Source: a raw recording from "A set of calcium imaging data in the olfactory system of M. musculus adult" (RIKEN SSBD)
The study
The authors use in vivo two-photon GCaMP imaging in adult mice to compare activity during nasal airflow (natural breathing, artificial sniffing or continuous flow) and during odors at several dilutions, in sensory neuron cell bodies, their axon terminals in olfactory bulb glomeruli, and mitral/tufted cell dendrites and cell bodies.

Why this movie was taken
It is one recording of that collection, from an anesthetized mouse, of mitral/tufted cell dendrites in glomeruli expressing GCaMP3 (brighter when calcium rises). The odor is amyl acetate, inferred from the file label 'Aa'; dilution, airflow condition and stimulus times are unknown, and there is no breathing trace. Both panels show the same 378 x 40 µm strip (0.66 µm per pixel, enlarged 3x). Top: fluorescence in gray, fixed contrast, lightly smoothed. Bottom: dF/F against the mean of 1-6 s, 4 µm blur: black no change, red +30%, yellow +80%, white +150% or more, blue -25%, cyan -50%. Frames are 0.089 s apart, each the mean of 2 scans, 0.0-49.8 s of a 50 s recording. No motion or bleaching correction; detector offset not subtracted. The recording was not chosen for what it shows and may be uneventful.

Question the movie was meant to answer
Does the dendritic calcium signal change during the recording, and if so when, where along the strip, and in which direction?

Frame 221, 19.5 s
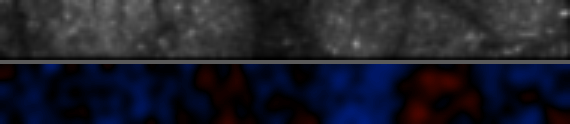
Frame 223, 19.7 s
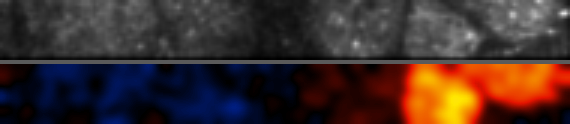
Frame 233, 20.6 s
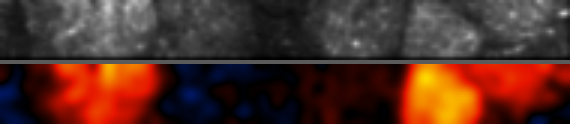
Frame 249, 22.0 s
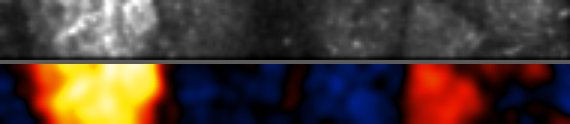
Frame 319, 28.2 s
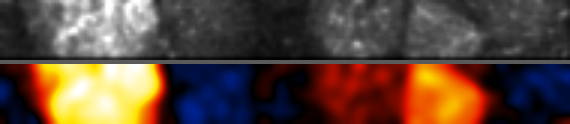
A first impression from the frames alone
Two sides of the strip are driven about half a breath out of step, and the largest response starts last. Seen: the pair rises at 19.6-19.7 s while the late glomerulus is slightly negative; the late one joins near 20.4 s. The late one then peaks at 20.6, 21.15, 21.6 and 22.1 s and the pair at 20.8, 21.3 and 21.8 s. The 28.2 and 28.4 s frames still show the opposition: pair high and late one lower, then the reverse. Known: glomeruli differ in inhalation-locked latency. Inference: a delay near half a cycle, with an onset more than one breath later, could reflect different receptor affinity or odor access, an exhalation-phase or retronasal component, or reciprocal inhibition. An ordinary onset delay alone would not predict a fixed opposition over 10 s.

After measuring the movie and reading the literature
One glomerulus answers each sniff half-cycle late
During what looks like a 10-second odor response in one anesthetized mouse, one patch of smell-processing nerve branches brightened about a third of a second after three other patches on all 17 cycles of a breath-like rhythm, although beforehand it was never opposed to them.

First, the limits: this is one response in one recording, without breathing trace, odor times, repeats or sensory-terminal imaging. The timing is shown; its cause is not.

In this strip of mitral/tufted dendrites a response begins at 19.6 s with a 1.88 Hz rhythm, taken to be breathing. The reader's timing is right. G4 and G5 start at 19.6-19.7 s; the large glomerulus L starts last, at 20.4 s, about 1.5 cycles after G4. L then peaks 0.323 +/- 0.025 s after G4 (16 cycles) and is antiphase to G3, G4 and G5 on 17 of 17 cycles. G3 joins the early pair, so the split is three against one.

Repeated frames, saturation, lateral motion and frame averaging do not explain it, and injected ripples were recovered correctly. Deconvolution leaves the phase unchanged, and no tested linear filter of G4 gave both L's slow envelope and its ripple.

Before the odor L was never antiphase to G3 (0 of 34 cycles; 27 of 34 within 60 degrees). That ripple is only 2-3% and, although absent at this size from the dark gap and G2, could include axial motion or out-of-focus light. If neural, L's late phase appears only with odor. When the early group stops near 29.5 s, L decays slowly and gives ten more peaks to 34.0 s at unchanged relative depth. The early glomeruli seen here are therefore not needed to sustain its rhythm. In that tail, however, L is antiphase to the now weak G3 on just 2 of 9 cycles, so a fixed half cycle is shown only for the response itself.

Local inhibition is a serious rival (about 25%). Neighbor G2 drops about 10%, dips at the first two G4 peaks before L responds, and is antiphase on 17 of 17 cycles, as L is; later dips may be light from L.

My best reading (inference, about 55%) is a late, slowly recruited and slowly cleared odor drive. Near 1.9 Hz, a constant 0.3 s delay is a constant half cycle and needs no special mechanism. Exhalation or retronasal drive, and mitral versus tufted contributions, remain open.

The nearest paper opened, PMC8059884, reports glomerulus-specific latencies, slow facilitation and prolonged offsets in the input to these dendrites, with smaller awake latency spans. Left as new is the size and constancy of the lag in this one case and its absence beforehand. The likely source, Iwata et al. 2017, is about phase coding and could not be read; this file is apparently its Fig. 4A. A solid observation, but a single example of a known kind.

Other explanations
1. Inhibition tied to the early sniff phase carves L's ripple (about 25% as main cause). For: neighbor G2 is lowered by about 10% and is antiphase to G4 on 17 of 17 cycles, like L; it dips to -0.11 and -0.14 at the first two G4 peaks, before L responds (pre-odor minimum -0.07, SD 0.029). Against: L's ripple depth is unchanged for over 4 s after G4 and G5 fall silent and G3 is near its pre-odor ripple; L's fall rates (about 2 per s) are slower than G4's (about 4 per s), so a pause plus indicator decay suffices. G2's later ripple may also be light spread from L. Glomeruli outside the strip could still inhibit L.
2. Exhalation-phase or retronasal drive (about 10%). For: half-cycle lag and an after-response. Against: nothing direct; untestable without breathing.
3. Mitral-dominated vs tufted-dominated tufts (about 8%). The two types lock to different sniff phases, but the cell mix is unknown.
4. Indicator kinetics or one slow filter of G4's drive: unlikely. Deconvolution leaves -169 deg (tau 0.3-0.6 s), though G4's inferred drive goes negative, so those taus are not exact. Filters fitting L's envelope (R2 0.94-0.95) give 2-14% of its ripple; those matching the ripple reach R2 0.30 at most.
5. Artefact for the response-period antiphase (repeats, aliasing, saturation, filtering, lateral motion): under 3%. Aliasing would need a true rate near 9.4 Hz.

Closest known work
Nearest paper opened: PMC8059884, glutamate input to mitral/tufted dendrites. Same: glomerulus-specific inhalation-linked latency, slow facilitating responses, prolonged offset. Differs: glutamate sensor; awake latency range 127 ms onset, 187 ms peak. Left as new relative to the passages read: one case with a 0.32 s lag, held for 17 of 17 cycles, in a glomerulus that was never antiphase in 34 pre-odor cycles.
PMC7378796 (opened, passages): tufted and mitral cells lock to different sniff phases; sensory terminals to varied phases. Differs: cell type or input, not tufts compared within one odor response.
PMC6597857 (opened, passage): long-latency mitral/tufted responses, feed-forward inhibition proposed. Differs: single artificial inhalations.
PMC6768483 (opened, passages): amyl acetate, sensory terminals, location-dependent first-sniff timing.
PMC3610170 (opened, none of the sought words matched): mitral/tufted calcium dynamics, anesthetized and awake.
PMC9008203, PMC10957668 (opened, passages): reviews on retronasal/exhalation coupling and cell-type phase.
PMC6397951, PMC3626767, PMC4208450 (abstracts only): glomerulus-specific onset latencies; retronasal maps.
Iwata et al. 2017: not available, not opened.

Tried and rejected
Evidence against or limiting my reading:
- After 29.6 s antiphase to G3 holds on 2 of 9 cycles only; against G5, 0 of 9 (3 near in phase). The reference is weak then. In seconds the lag drifts from about 0.31 to 0.36 s as cycles shorten (my arithmetic on a check peaks), so I claim no phase jump.
- After 35 s L's ripple is only 0.017 and its phase scattered: 18 of 27 near in phase, 3 of 27 antiphase.
- Pre-odor ripple: 2.3-2.7% throughout L, 0.8% in the dark gap, 0.4% in G2; it survives removal of the gap and G2 signal (R 0.80, lag 38 deg), but axial motion or out-of-focus light is not excluded.
- G2's drop passes 3 SD at 19.79 s but 5 SD only at 26.36 s.
- G4 amplitude vs L fall, cycle by cycle: r=0.49, n=16, mildly for inhibition or shared sniff size.
- Even and odd frames differ by 17 deg.
Rejected: repeated frames; saturation, at most 5% of pixels; lateral motion, at most 0.13 display px at the rhythm; slow linear filter.
Projection or averaging: each frame is the mean of 2 scans and the strip is a single plane lightly smoothed; further pair-averaging leaves the phase at -168 to -171 deg, so averaging does not create it. The dF/F display and its baseline window affect amplitude, not phase.

